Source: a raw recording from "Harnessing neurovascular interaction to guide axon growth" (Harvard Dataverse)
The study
The authors grow microvessels from human brain endothelial cells (hCMEC/D3) and pericytes in collagen/hyaluronan gels for spinal cord repair, and test their barrier by perfusing 4-kDa FITC-dextran through the gel, outside the vessels.

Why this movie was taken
One of several stage positions in pilot device 5, about day 6 by file dates; neighbouring fields may overlap and a field need not contain a lumen. No thrombin is mentioned; culture condition is unknown. Single confocal plane, 488 nm, shown in grey: GFP pericytes (bright cells) and dextran (diffuse) share the channel; endothelial cells are unlabelled. Regions without dye, cells or lumens, would look dark. Cells and dye are inferred from the paper. 1.24 µm/pixel, 203 frames, 0-132.8 min, every 30 s, about 40 s from frame 128. Files are joined across pauses after frames 12, 66, 127, 173, 179, 187 and 195. Pump rate: unknown at first, 1 µL/min from frame 67, 3 µL/min from frame 128. Time 0 is frame 1; perfusion onset is unrecorded. Fixed contrast, gamma 0.7; unregistered, so drift can move cells or take them out of plane. Abrupt view changes at frames 159, 160, 174, 175, 200 and 201, and horizontal seams, are artefacts.

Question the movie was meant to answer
How does dextran fluorescence change over time and across the field, and does it differ between the gel and cells or lumens?

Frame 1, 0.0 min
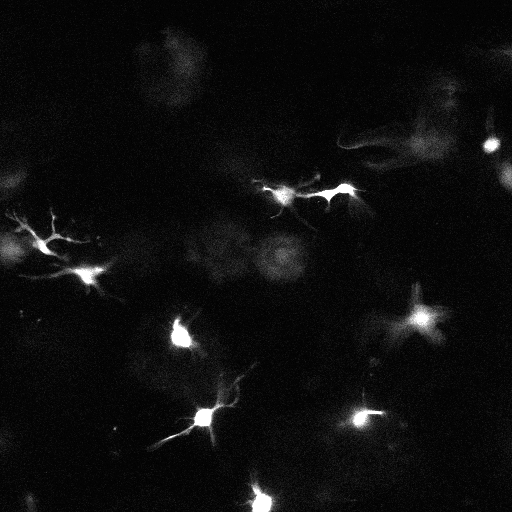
This gel is a stripped-down model of brain microvasculature. Brain endothelial cells, unlabelled here, are meant to assemble into tubes sealed by tight junctions, while pericytes reach through the collagen/hyaluronan matrix and, in the brain, wrap capillaries and help tighten the barrier. The 4-kDa dextran is small relative to the pores of most collagen gels, so it should move through the matrix by diffusion and any flow the pump drives. Because it is supplied outside the vessels, an intact endothelium should delay its entry and leave a lumen dark against a brightening gel; cell bodies with intact membranes should also exclude it.

At this moment the gel holds little detectable dextran: the matrix between cells is nearly black, so the dye has probably not yet arrived in quantity. The signal comes mainly from GFP pericytes, which sit scattered rather than lined up along an obvious tube. Several extend branched processes from a compact body, as expected of cells spreading in three-dimensional matrix, and two near the centre appear joined by a process, though contact is unproven. Others look rounder with few processes, which could mean poor spreading or just how the plane cuts them. Hazy bodies are probably cells above or below focus. Without dye, no lumen can be recognised or ruled out.

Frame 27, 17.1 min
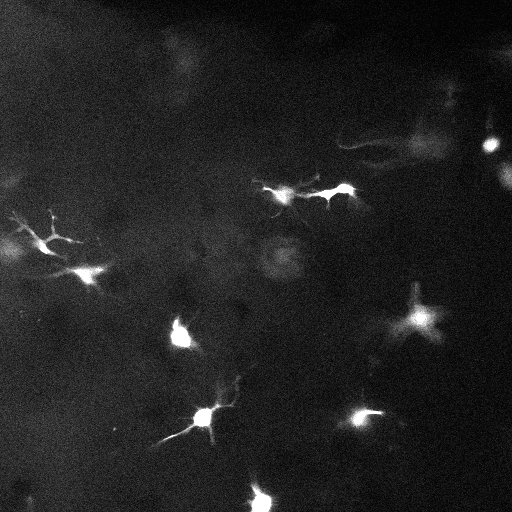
Dextran is now entering the matrix from one side. The gel stays nearly black through 5.9 min, then brightens in the upper left by 8.5 min. The dye front crosses toward the right, and the lower left overtakes the upper left on the way. By 17.1 min dye reaches the whole field, but the right side holds only about a fifth as much signal as the lower left and the upper edge is weak too, so the gel is still filling. The recording pause after frame 12 lasts about 3 min and falls at the onset; by the recorded intervals this frame is at about 15 min. In water 4-kDa FITC-dextran diffuses at about 1.5 x 10^-6 cm2/s (PMC3821608), enough to spread a few hundred micrometres in ten minutes, so the gradient alone cannot separate diffusion from pump-driven flow.

Small dark patches, clearest near the rounded pericyte left of centre, now stand out in the brightening gel. These are probably unlabelled endothelial cells or small lumens excluding dextran; no continuous tube wall is visible.

Pericytes keep their positions and overall shapes, so dye arrival causes no obvious contraction. Their faintest processes and some hazy bodies fade, which focus drift, bleaching or lost contrast could explain without retraction.

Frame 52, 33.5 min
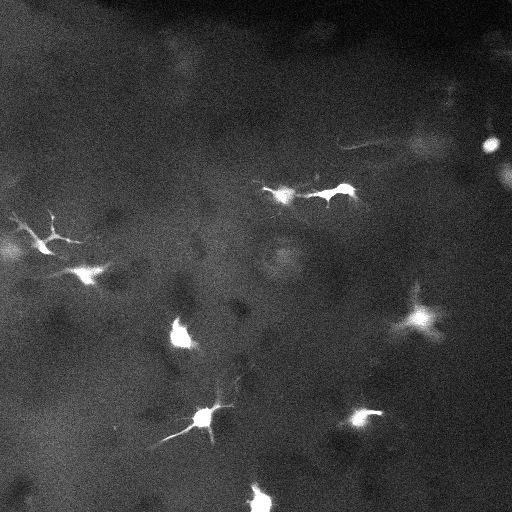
Dextran keeps accumulating in the matrix, as expected when supply still outpaces loss and the pores offer little resistance. The gel brightens gradually through 33.5 min with no plateau. The right side is rising too but remains dimmer than the lower left, so the field has not equilibrated. The upper edge stays nearly black, so it may be a gel boundary, device structure or poorly lit region rather than simply late-filling gel, as I implied earlier.

The brightening matrix now reveals more dye-poor patches, above the rounded pericyte, to its right, and beside other pericytes. They gain signal more slowly than the surrounding gel, which supports exclusion by intact membranes. Many are roughly cell-sized and separate, so unlabelled endothelial cells or small clusters seem likelier than a continuous vessel, though cross-cut lumens remain possible. Their soft edges probably include out-of-focus dye, so residual signal inside does not prove leakage.

Pericyte bodies and main processes hold their places. Fine processes fade gradually, more consistent with bleaching, focus drift or lost contrast than retraction.

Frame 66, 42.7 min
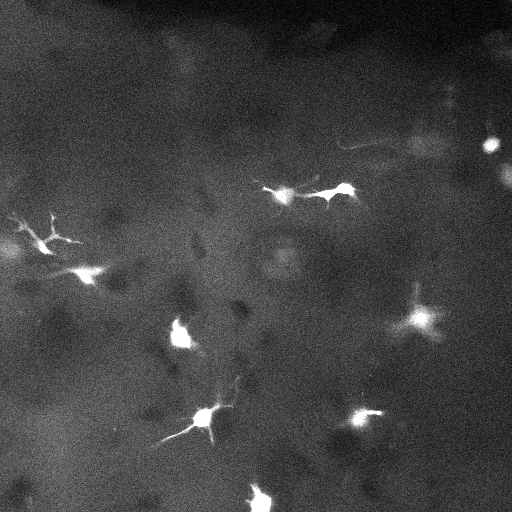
Dextran continues to build up in the matrix, but the two sides now differ in pace. The lower left gains about a fifth over this interval, at roughly half its earlier rate, as expected when the concentration difference from the source shrinks. The right side gains more than a third at almost its earlier rate, so it is still in its main filling phase. The lower left remains richest in dye, with the right side and upper edge dimmer, so there is still no sign of equilibrium.

Dye-poor compartments keep their positions and stand out more clearly. One beside the central gel region now has an elongated, cell-sized outline, and those near the rounded and lower pericytes persist. None fills abruptly, which favors continued exclusion by intact cells or closed small lumens; a single plane cannot distinguish them or show a connected vessel.

Pericyte bodies stay anchored. The left cell of the central pair and the lower pericyte each show a thin process more distinctly, while the curved process at upper right fades. This mixed pattern makes bleaching alone, which I suggested earlier, less likely; slight focus drift fits better, though local process remodeling remains possible.

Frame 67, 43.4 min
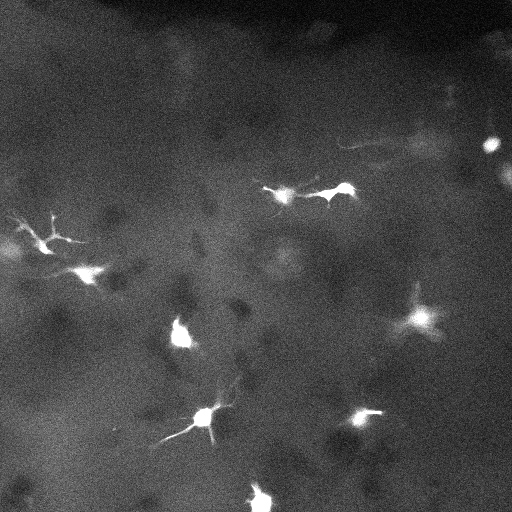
The gel holds more dextran, with about 16% more signal on the dimmer right side and 6% more in the lower left, as expected if dye is still moving into less-filled matrix. These two frames straddle a recording pause of about 5 min, so this is continued filling across the gap rather than a sudden step. The pump is listed at 1 µL/min from here, but one frame cannot show whether flow has changed delivery.

The pericytes stay anchored, with no sign of contraction or migration. The right-hand cell's arms look broader and softer, while the curved process at upper right changes in which stretch is visible. Mixed changes in separate cells at a file join fit a small focal shift better than coordinated remodeling.

That shift also matters for the barrier: the elongated dye-poor compartment near the centre becomes fainter, but this alone is not evidence of leakage. The neighbouring compartment and those beside the lower pericytes remain dark, consistent with continued dextran exclusion.

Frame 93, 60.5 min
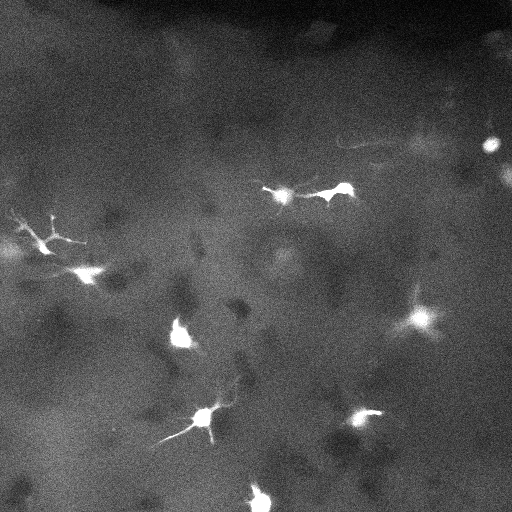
The gel is still filling steadily, with no plateau yet. Over about 13 recorded minutes at the listed 1 µL/min the lower left gains about 16% and the right about 28%. Uptake has slowed as concentration differences shrink, but no sampled region of gel below the dark edge has stopped. The lower left remains richest, partly because the right began filling later, though uneven illumination or gel depth could also contribute. The upper edge stays dark, further weakening late filling as its explanation.

Dye-poor compartments persist, and the elongated one near the centre regains definition along with those beside the rounded and lower pericytes. That supports my focal-shift reading over leakage. Sustained exclusion fits intact cells or small closed lumens, but no continuous vessel wall links them.

Pericytes remain anchored without contraction. The right-hand cell's upward process gradually looks thinner and the curved process at upper right shows its hooked end, which slow focal drift explains more easily than remodeling.

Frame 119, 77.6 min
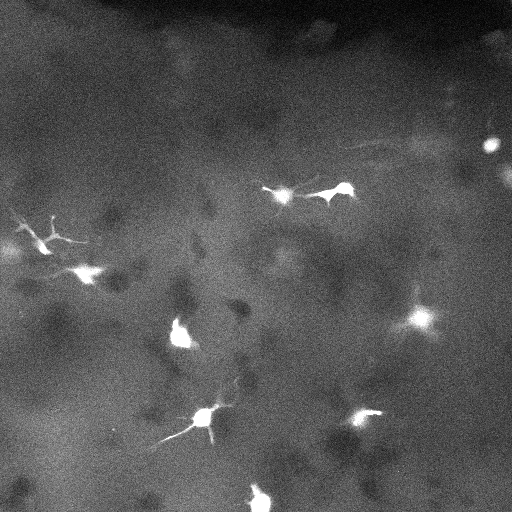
The matrix is still taking up dextran everywhere, more slowly than before. Over about 13 recorded minutes the right gains about 19% and the lower left about 12%. The right is therefore catching up in proportion, from about 48% to 52% of the lower left, although the absolute gap has not narrowed. This continued slow rise fits a gel still approaching its source concentration, and uneven illumination could still account for part of the remaining difference.

The dye-poor compartments have not filled to match the gel. Those near the centre, beside the rounded pericyte and under the lower right pericyte stay dark, and one above the lower pericyte now has a rounder outline. About an hour of exclusion argues for intact membranes or sealed small lumens, but the rounder outline could reflect a new focal level.

Pericyte bodies remain anchored. The right-hand cell's upward process, the upper-right hook and the lower pericyte's fine branches become fainter; slight defocus, bleaching and brighter surrounding dye could explain this without retraction.

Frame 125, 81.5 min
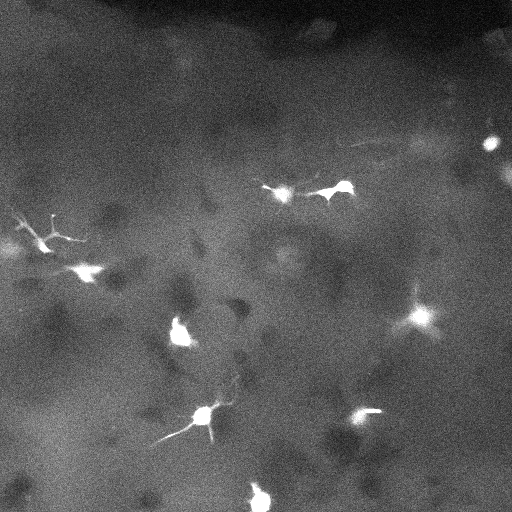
The gel keeps taking up dextran at its slow pace. Over these 3 recorded minutes the right gains about 3-4% and the lower left about 2%, in line with the preceding trend, so neither side has reached steady state and the left-right difference persists.

Unlabelled compartments still exclude dye, including those beside the rounded pericyte and under the lower right pericyte. The one near the centre now shows a sharper, curved outline with a thin extension, which looks more like a spread endothelial cell than a cross-cut lumen, though one plane cannot settle it. Nothing suggests sudden membrane or barrier failure.

The pericytes all shift about 2 µm together toward the dark upper edge, as sample drift would produce, rather than migrating individually. The right-hand cell's arms and the lower pericyte's curved branch become clearer again, while part of the upper-right process fades. The fading I noted at 77.6 min was therefore probably focal change, since bleached or retracted processes would not readily return in place.

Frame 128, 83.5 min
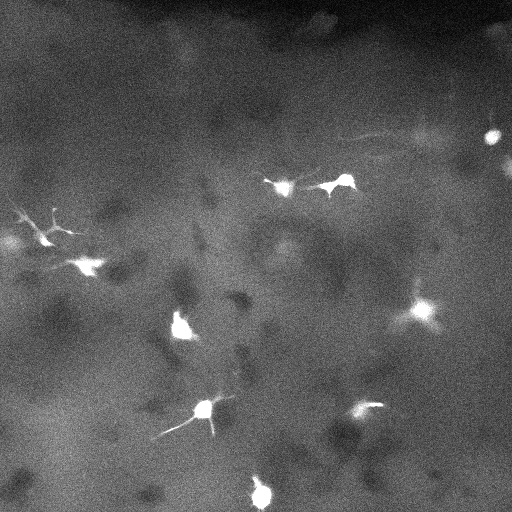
The gel goes on filling slowly: across the step, which includes an almost 9-min recording pause, the lower left gains about 3% and the right 7% or more. The current frame is the first listed at 3 µL/min, so it cannot yet show whether faster pumping changes delivery.

Pericytes and dye-poor compartments move together by about 8 µm toward the dark upper edge, most of it in one frame before the pause. Two neighbouring fields of the device make the same move, so the stage or whole device shifted and the cells did not migrate. With it, the lower pericyte loses the thin end of its curved branch within a single frame and the process joining the central pair fades almost to background, while the upper-right process and the pair's fine branches become clearer. Such opposite changes again point to a new focal level rather than retraction.

Unlabelled compartments still exclude dye. Patches between the rounded and lower pericytes look sharper, and a broad, faint dye-poor zone surrounds the hazy body below the central pair. That zone could be out-of-focus endothelial cells grouped near a pericyte, but no lumen wall is resolved.

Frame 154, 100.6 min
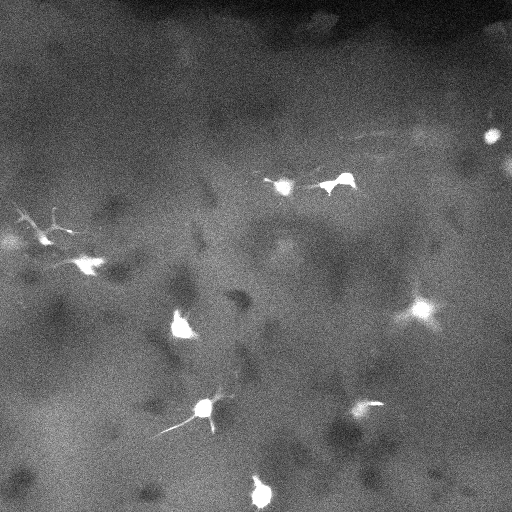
The gel is still taking up dextran. Over about 18 min at the listed 3 µL/min the right gains about 17-19% and the lower left about 9%. In absolute terms the right rises at almost the same pace as under 1 µL/min, so tripling the listed pump rate brings no clear acceleration. Movement of dye through the gel may set the pace, or the extra flow may bypass this region.

Unlabelled compartments still exclude dye, and the brighter matrix reveals more of them: small patches around and beyond the lower right pericyte and faint ones above the right-hand pericyte. Their scattered, roughly cell-sized form again favors single endothelial cells or small clusters over a vessel. The compartments brighten only in proportion to the matrix, so faster pumping causes no visible filling of them.

Pericyte bodies stay anchored without contraction. The process that joined the central pair is now interrupted by a gap, although the two bodies stay about 75 µm apart. The pair's fine branches and the upper-right process fade too, and the lower right pericyte's body dims. Slow focal change explains all of these more simply than loss of a contact, which one plane cannot exclude.

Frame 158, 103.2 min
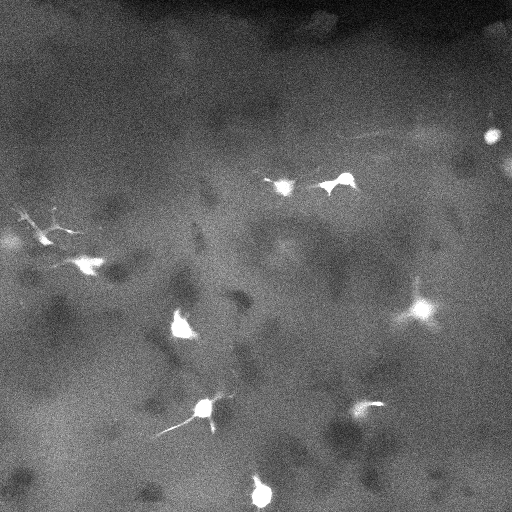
The gel shows no net dextran uptake over these 2.6 min at the listed 3 µL/min. The matrix does not brighten on either side, and the small differences are no larger than frame-to-frame flicker. That fits the very slow filling described at 100.6 min, but the interval is too short to show whether filling has stopped.

Unlabelled compartments keep excluding dye, including those beside the rounded and lower pericytes. The curved one near the centre again shows its thin tapering extension, which favors a spread endothelial cell over a cross-cut lumen, though a single plane leaves this open.

Pericytes stay anchored. The right-hand cell's upward process gradually sharpens while its lower right arm softens, and the lower pericyte's long process becomes slightly clearer. Such opposite changes within one cell probably reflect slow focal drift through a three-dimensional arbor rather than growth and retraction. The fine branches that faded by 100.6 min may likewise have left the plane.

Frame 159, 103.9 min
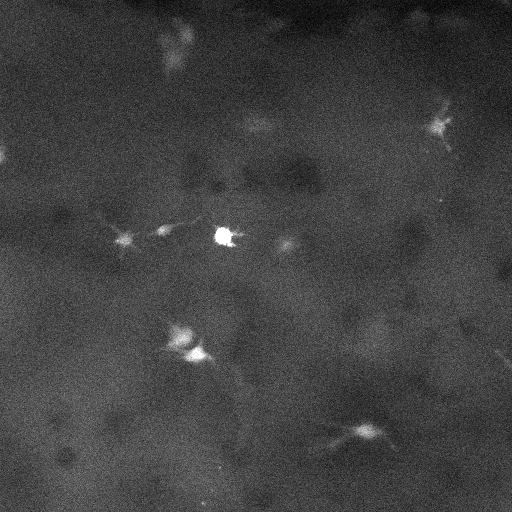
The gel has not lost dextran or rearranged its cells in 40 s: this frame almost certainly samples another depth or position, matching a listed view change. Every familiar pericyte is replaced by a different arrangement at once. The matrix is dimmer throughout, but diffusion could not clear dye across a field about 0.6 mm wide this quickly, so no uptake or loss can be read from this step.

The newly sampled matrix also holds dextran around scattered pericytes. Two lie close together below the centre, though contact is unproven, and others extend short or branched processes. Dye-poor patches persist here, including a cluster above the brightest cell, probably unlabelled endothelial cells; no lumen wall is resolved.

The dark upper edge and somewhat brighter lower left recur in this different view. That strengthens uneven illumination as part of the gradient I earlier tied to filling, although a gradient shared by neighbouring gel remains possible.

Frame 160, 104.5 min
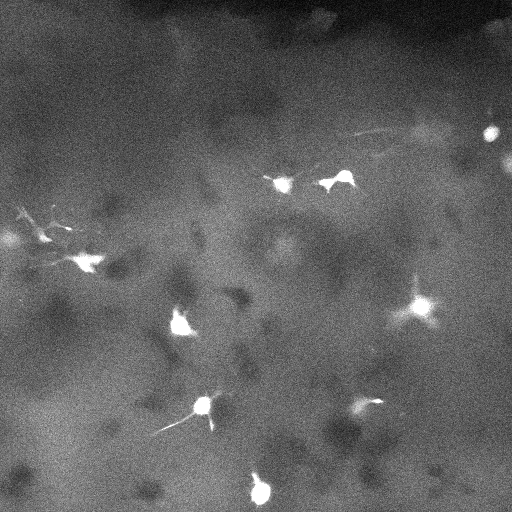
The original gel region is back, and its cells appear essentially unchanged across the one-frame excursion. The central pair, the right-hand pericyte with its upward process and the lower pericyte with its long process all reappear together, in the arrangement described before. Cells could not rebuild such arbors in 40 s, so this supports my reading that 103.9 min sampled another depth or position.

Dextran signal returns throughout the matrix just as abruptly, too fast for diffusion or the pump to refill so wide a field. The dimmer gel at 103.9 min was therefore not washout. Light loss at a deeper plane could explain it, though a different position with less dye remains possible.

Unlabelled compartments still exclude dextran, including the patches beside the lower pericyte and under the lower right one. The curved compartment near the centre keeps its tapering extension, again favoring a spread endothelial cell. Neither barrier failure nor pericyte contraction is evident.

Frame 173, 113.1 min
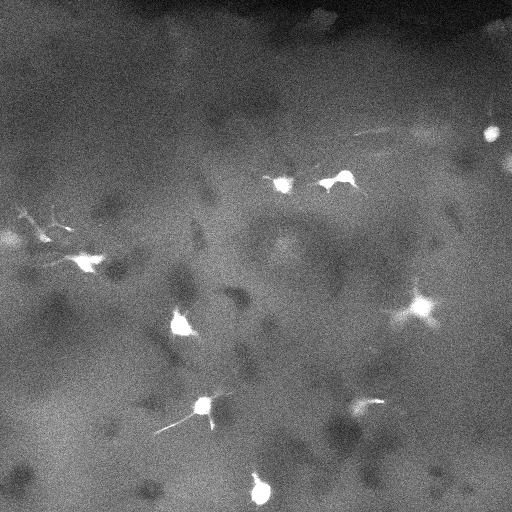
The gel is still slowly taking up dextran. Over almost nine minutes at the listed 3 µL/min the right gains about 7% and the lower left about 4%, a gradual rise with no sign of acceleration, so sustained faster pumping still gives no clear boost to filling here.

Unlabelled compartments go on excluding dye. A narrow, slanted one above the right-hand pericyte and another left of the centre gradually become better defined. Their tapered shapes suggest elongated endothelial cells, though short sprouts or obliquely cut small lumens would look similar, and no connected vessel wall appears.

Pericyte bodies stay anchored. The right cell of the central pair and the lower pericyte each show more of a thin process, while the right-hand cell's upward arm looks weaker. With compartment edges sharpening over the same period, slow focal drift is the likelier explanation, although local process extension cannot be excluded in one plane.

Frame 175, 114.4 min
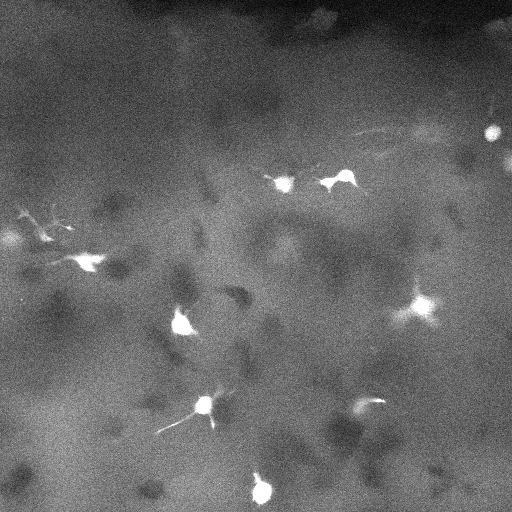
The gel's dextran and cells are essentially unchanged across this step, although it spans a recording pause and may be longer than labelled. At 113.7 min the movie briefly samples another depth. Much of the cell pattern changes, but several pericytes stay in register: the left one persists, the right-hand cell shows crisp, slender arms, and the hazy bodies below the central pair and beside the upper-right process become brighter or resolve. That settles this excursion as depth rather than position and makes depth likelier at 103.9 min too.

The pericytes therefore form a layered population, with single arbors spanning several planes. The right-hand cell's soft arms in the original plane are out of focus, not retracting.

Dye-poor compartments also have depth: the curved one near the centre blurs at 113.7 min but returns with its tapering tip by 114.4 min, probably still excluding dextran. Several others span both planes, yet no lumen is traced. The dimmer matrix between was not washout.

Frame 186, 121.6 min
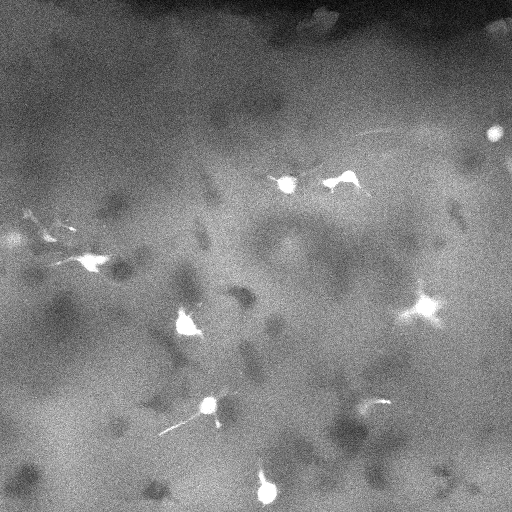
The matrix is taking up a fresh pulse of dextran. The gel rises only slowly through 117.0 min, then gains signal quickly after the recording pause: by 121.6 min the right is brighter by 40-50%, the centre by about a third and the lower left by about a fifth. The same surge appears at the same time in three neighbouring fields of this device, which rules out a local focal change. Its unequal size across the gel argues against a simple change of laser or detector gain. Renewed delivery to the whole device, from more flow or a stronger source, is the likeliest cause, although the pump record shows no new rate.

Focus also creeps: the curved central compartment's tapering tip fades, the bottom pericyte shows more of its upward process, and the lower pericyte's fine upper branches fade. The cells drift together by about 5 µm toward the right, and the other fields begin to drift the same way, so neither migration nor remodeling is needed.

Dye-poor compartments have not filled. They brighten only in proportion to the matrix, with no lag, as out-of-focus dye would produce; entry into them is not needed. Exclusion by intact cells or sealed small lumens therefore persists, without evidence of a leak.

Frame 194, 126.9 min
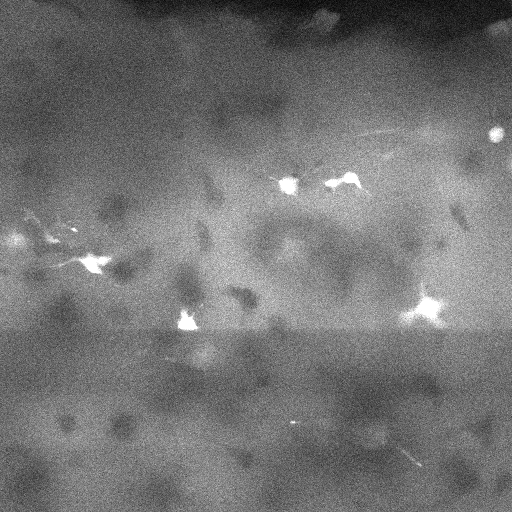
The gel's surge of dextran finishes and the matrix holds its new level. The right gains another 11-15% and the centre and lower left about 5%, nearly all by about 124 min; from then to 126.2 min no region brightens beyond flicker. The added dye is retained and does not fall back, as expected if delivery to the gel has stepped up and a new near-balance has been reached. Neighbouring fields also rise and then level or slow, which fits a device-wide change better than a focal shift here.

Unlabelled compartments still exclude dye, including those above the right-hand and rounded pericytes. The curved central one stays dark, and its share of the surrounding signal is unchanged, which argues against leakage.

Pericytes stay anchored without contraction, and the lower pericyte keeps its long process through 126.2 min. At 126.9 min it and the bottom pericyte have not died or retracted: the view changed partway through the scan, cutting straight across the rounded pericyte. The lower part now samples other hazy pericytes, a fine process and separate dye-poor patches, at another depth or position. Its dimmer matrix is not dextran washout.

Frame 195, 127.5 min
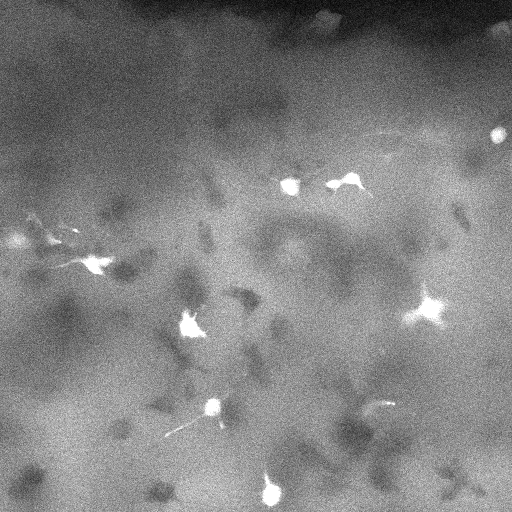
The lower gel is back in its original plane, with its pericytes apparently unharmed. The lower pericyte reappears with its long process and a short second one, and the bottom pericyte with its upward process, all in place. Arbors could not regrow within one frame, so this supports the mid-scan view change described at 126.9 min. The matrix signal returns just as abruptly, too fast for dextran to refill the gel, and the upper matrix shows no clear gain.

Unlabelled compartments in the lower gel still exclude dye, including a slanted one below the rounded pericyte and a branched one near the lower right edge. The branched outline favors a spread endothelial cell over a round lumen, though neighbouring cells could overlap to give it. The curved central compartment keeps its tapering tip, with no sign of a leak.

The pericyte I have called rounded has short spikes and a pointed foot, so it is at least partly spread. The pericytes shift slightly together, as in drift rather than migration.

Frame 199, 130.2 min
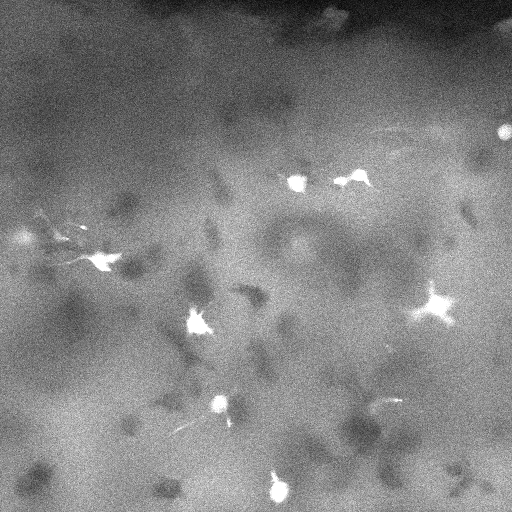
The gel remains near dextran steady state: neither the left nor the right matrix brightens beyond flicker, across a recording pause and about two further minutes at the listed 3 µL/min. Dye-poor compartments beside the lower and rounded pericytes have not filled, and the curved central one keeps its tapering tip, so exclusion by intact cells or sealed small lumens probably continues.

Pericytes and compartments drift together, with no individual migration. The lower pericyte's long process gradually fades near the body and along its length, while the right-hand cell's arms become crisper. The right-hand cell had crisp arms in the deeper or shallower plane sampled at 113.7 min, so the focus is probably creeping toward that level, making retraction unnecessary.

A dim arc now curves more clearly around the hazy body below the central pair. Grouped endothelial cells remain plausible, but an obliquely cut vessel wall is possible; because GFP and dextran share the channel, the bright centre's identity is uncertain.

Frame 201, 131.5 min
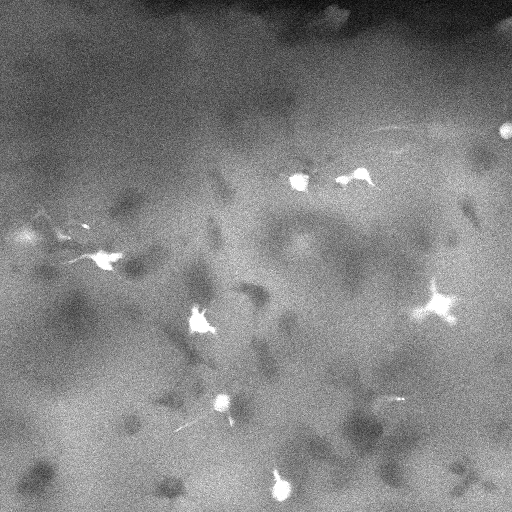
The gel and its cells are essentially unchanged across this interval. The matrix gains no dextran, and the dye-poor compartments beside the rounded and lower pericytes stay dark. The curved central compartment also keeps its tapering tip. Exclusion by intact cells or sealed small lumens therefore probably continues.

At 130.8 min, parts of the scan briefly sample another depth. The hazy centre inside the dim arc below the central pair sharpens there into a compact, bright body in the same place, and the hazy body at the far left does the same with a short process. Both are therefore probably GFP pericytes lying off the usual plane, so the arc's centre, whose identity I left open at 130.2 min, is unlikely to be a dextran-filled lumen. Dye-poor matrix persists around it, consistent with endothelial cells grouped near a pericyte, but no vessel wall is resolved.

The lower pericyte vanishes and returns with its processes in place, which rules out retraction; all cells drift slightly together.

